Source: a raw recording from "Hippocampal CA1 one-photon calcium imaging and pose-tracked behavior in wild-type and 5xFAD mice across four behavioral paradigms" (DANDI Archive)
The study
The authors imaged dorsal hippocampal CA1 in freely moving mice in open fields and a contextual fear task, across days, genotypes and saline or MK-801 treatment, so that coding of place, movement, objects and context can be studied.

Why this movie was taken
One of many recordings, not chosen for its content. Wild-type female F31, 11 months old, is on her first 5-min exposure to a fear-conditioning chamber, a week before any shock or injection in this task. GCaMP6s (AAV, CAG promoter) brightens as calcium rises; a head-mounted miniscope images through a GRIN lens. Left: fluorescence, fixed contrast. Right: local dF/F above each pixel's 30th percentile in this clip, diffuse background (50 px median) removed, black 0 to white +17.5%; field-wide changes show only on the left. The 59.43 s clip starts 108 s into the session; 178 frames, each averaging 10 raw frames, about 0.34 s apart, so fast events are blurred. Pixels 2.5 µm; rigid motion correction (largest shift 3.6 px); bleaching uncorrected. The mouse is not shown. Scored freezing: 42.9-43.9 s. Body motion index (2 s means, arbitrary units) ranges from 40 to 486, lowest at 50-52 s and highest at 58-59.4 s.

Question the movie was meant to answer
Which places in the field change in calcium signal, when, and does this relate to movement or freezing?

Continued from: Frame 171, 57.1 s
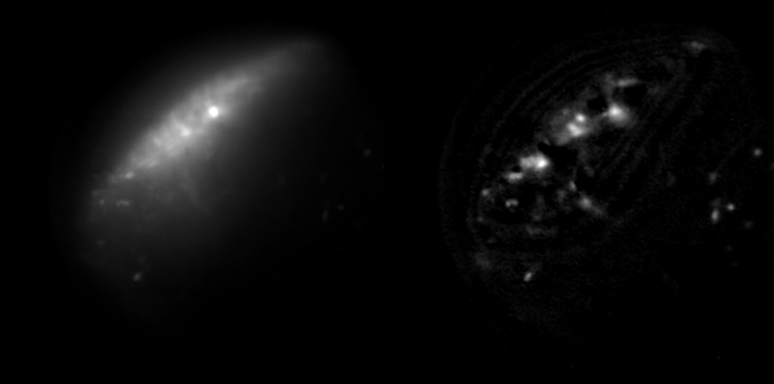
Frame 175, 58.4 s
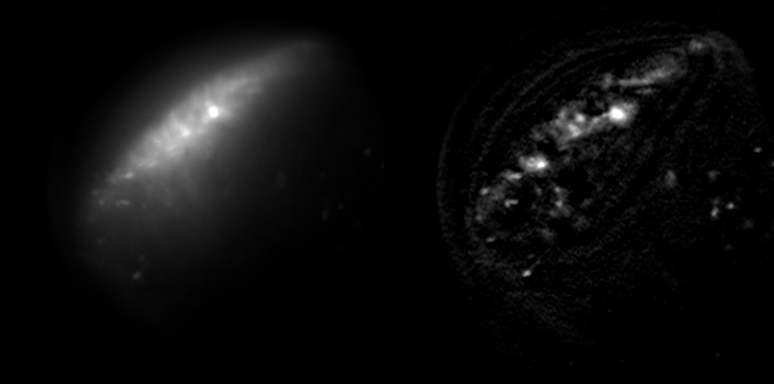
The whole band brightens as the mouse enters her most active stretch, while its compact sources keep separate time courses. Raw band fluorescence climbs about another 9% from 57.1 to 58.4 s, a field-wide rise that local background subtraction largely hides. Diffuse neuropil calcium during movement would fit, but so would a focus change or more out-of-focus light, because structures do not sharpen.

The lower-band source stays bright for over a second after its jump, easing by about a sixth, so a real burst looks likely. The lower member of the upper mid-band pair dims slightly and the upper member holds, while their halo becomes more textured. The source beside the brightest raw spot strengthens and spreads toward the pair, perhaps through continued firing plus neuropil.

The focus below the band vanishes by 58.1 s and the streak loses more than half its rise in the same second. GCaMP6s can fade this fast after a few spikes, so brief activity in a process remains possible beside a focus change.

From 57.8 s, a diffuse signal extends up the band from the elongated upper source, possibly neuropil. Timing alone cannot show locomotor coding, but a common rise with movement is present here. The isolated point keeps shrinking.

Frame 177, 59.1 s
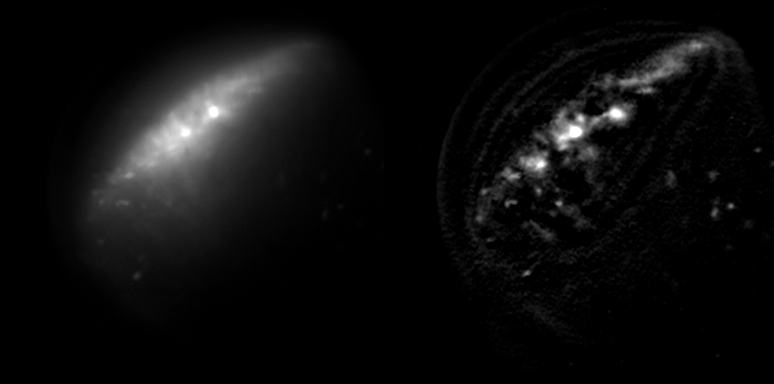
The mid-band cell that rose with the brightest spot at 6.0 and 29.9 s probably fires a strong new burst during the high-motion window. Its calcium climbs from 58.4 s to the display ceiling at 58.8 s and stays there at 59.1 s, and the matching raw spot brightens nearly to the level of the band's brightest spot. It lies between and just below the pair that lit at 55.7 s, about 18 µm from the nearer member, so it is a third source rather than one of them. The upper member of that pair simply holds its level. In-plane position barely changes, so firing explains the surge better than displacement.

Around it, raw fluorescence of the whole band keeps rising, about 30% above its level at 54.7 s. This common rise accompanies the highest motion of the clip. It may be neuropil and out-of-focus calcium, but focus and scattered light could contribute, because the dim margins also brighten. The diffuse upper signal reaches the far upper end as part of it.

The source beside the brightest raw spot and the lower-band core hold roughly steady, and the lower-band core's smaller neighbour fades. A faint patch below the cluster could be blurred neuropil. The isolated point continues to dim. Movement and a field-wide rise coincide here, but one cell's burst cannot establish movement coding.

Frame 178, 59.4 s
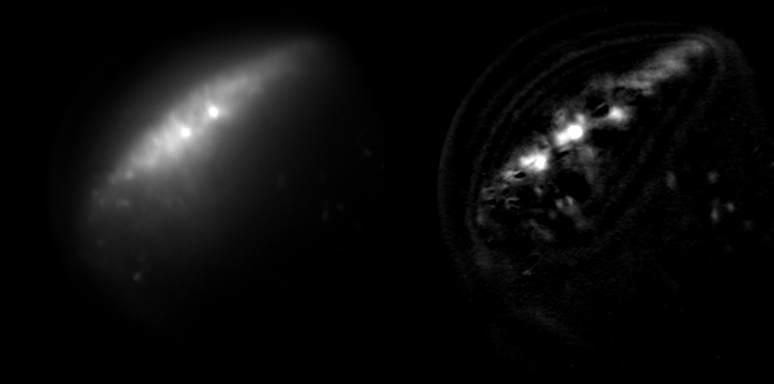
The cell that burst at 59.1 s keeps its calcium at the display ceiling and stays bright in raw fluorescence, so the event outlasts one averaged frame, as GCaMP6s decay or continued firing would predict. Raw fluorescence of the whole band stays near its peak, still close to 30% above its level before this active stretch.

This last frame is blurred, most strongly in the lower band, as if the tissue moved by several micrometres while it was being averaged. Sharp dark slits and paired streaks appear in the same step. The apparent brightening of the lower-band source, and the weakening beside the brightest raw spot, therefore cannot be read as new firing or decay.

The isolated point's displayed rise nearly disappears while its raw spot remains about twice as contrasted as at the start of the clip. Its calcium is falling, but it has not clearly returned to its starting level.

Across this clip, compact sources rise and fall on their own schedules, while diffuse band fluorescence tends to be higher when the mouse moves more. One brief freeze and one strong active stretch cannot separate neural coding from motion effects.

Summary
CA1 pyramidal cells fire when entorhinal, CA3 and local inhibitory inputs favour them, and GCaMP6s reports the calcium that follows. During this first visit, activity had two layers: compact sources on their own schedules, and a diffuse brightness shared by the whole band. An oval below the band, probably a cell, declined slowly from about 11 s and was gone by 37.9 s. An upper-band focus sharpened at 11.4 s, and a lower-middle patch strengthened around a compact core at 13.8-14.1 s. An isolated point stepped up near 8.4, 18.8, 21.8, 31.9, 34.6 and 39.5 s, then declined to the end. A cell near the field's edge, with a visible process, stepped up at 18.5, 28.5, 38.3, 44 and 48 s. A broad rise at 22.5 s broke into foci, including a lower-band source lasting until about 32 s. The brightest raw spot and a smaller mid-band site rose together at 6.0 and 29.9 s; the smaller one surged again at 58.8-59.1 s, beside a pair that had lit at 55.4-55.7 s. Compact sources often outlasted diffuse signal. In-plane movement was mostly well below 1 µm, so focus and blur are the main remaining artefacts.

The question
Partly. Where and when calcium changed is clear for the compact, lasting sources: the oval, isolated point, edge cell, lower-band source (22.5-32 s), brightest spot (29.9-38 s) and late mid-band cell. None shows a reliable tie to behaviour. Mid-band signal was lowest at 42.6 s, before the freeze, and recovered within it; the edge cell's step at 43.6-44.3 s had equals without freezing. At lowest motion (50-52 s), sources both rose and faded. Diffuse raw band fluorescence does track movement: its 2 s means correlate with body motion (r about 0.6, or 0.4 without the last 4 s), and it climbs about 30% from 54.7 to 59.1 s as motion peaks. Only about 2-3% of time-shifted alignments match this as well. The same relation appeared in this mouse's open-field clip and in two of four other mice, but not in the other two. Neuropil calcium during movement would fit; focus, scattered light and blood flow cannot be excluded.

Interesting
1. The oval, isolated point and edge cell lie outside the band and decay over roughly 10 s or longer after stepwise or prolonged rises. They could be interneurons, glia (CAG permits both) or cells with slow clearance. Most CA1 PV and over half of SOM interneurons speed up with running in other mice [PMC10808551], but these cells stay high through quiet periods. Duration is fairly certain; identity is not. Post hoc staining or cell-type-restricted GCaMP would test this.

2. The smaller mid-band site was raised at 0.0 s, rose with the brightest spot at 6.0 and 29.9 s, and surged at 58.8-59.1 s without a matching burst there. Shared input may bind the two cells only sometimes; synchronous CA1 ensembles are known during novel exploration [PMC12517686]. Moderate confidence for reactivation, low for shared tuning. Faster source extraction with tracked position over the whole session would test both.

3. Soft patches repeatedly faded before their compact cores, as at 14-16 s and 22-24 s. Shared input to neuropil may end while some cells keep firing. Low to moderate confidence, because blur, focus and background subtraction can mimic it. Two-photon imaging with soma-targeted and axonal indicators, plus a calcium-independent reference for the movement-linked rise, would separate these.

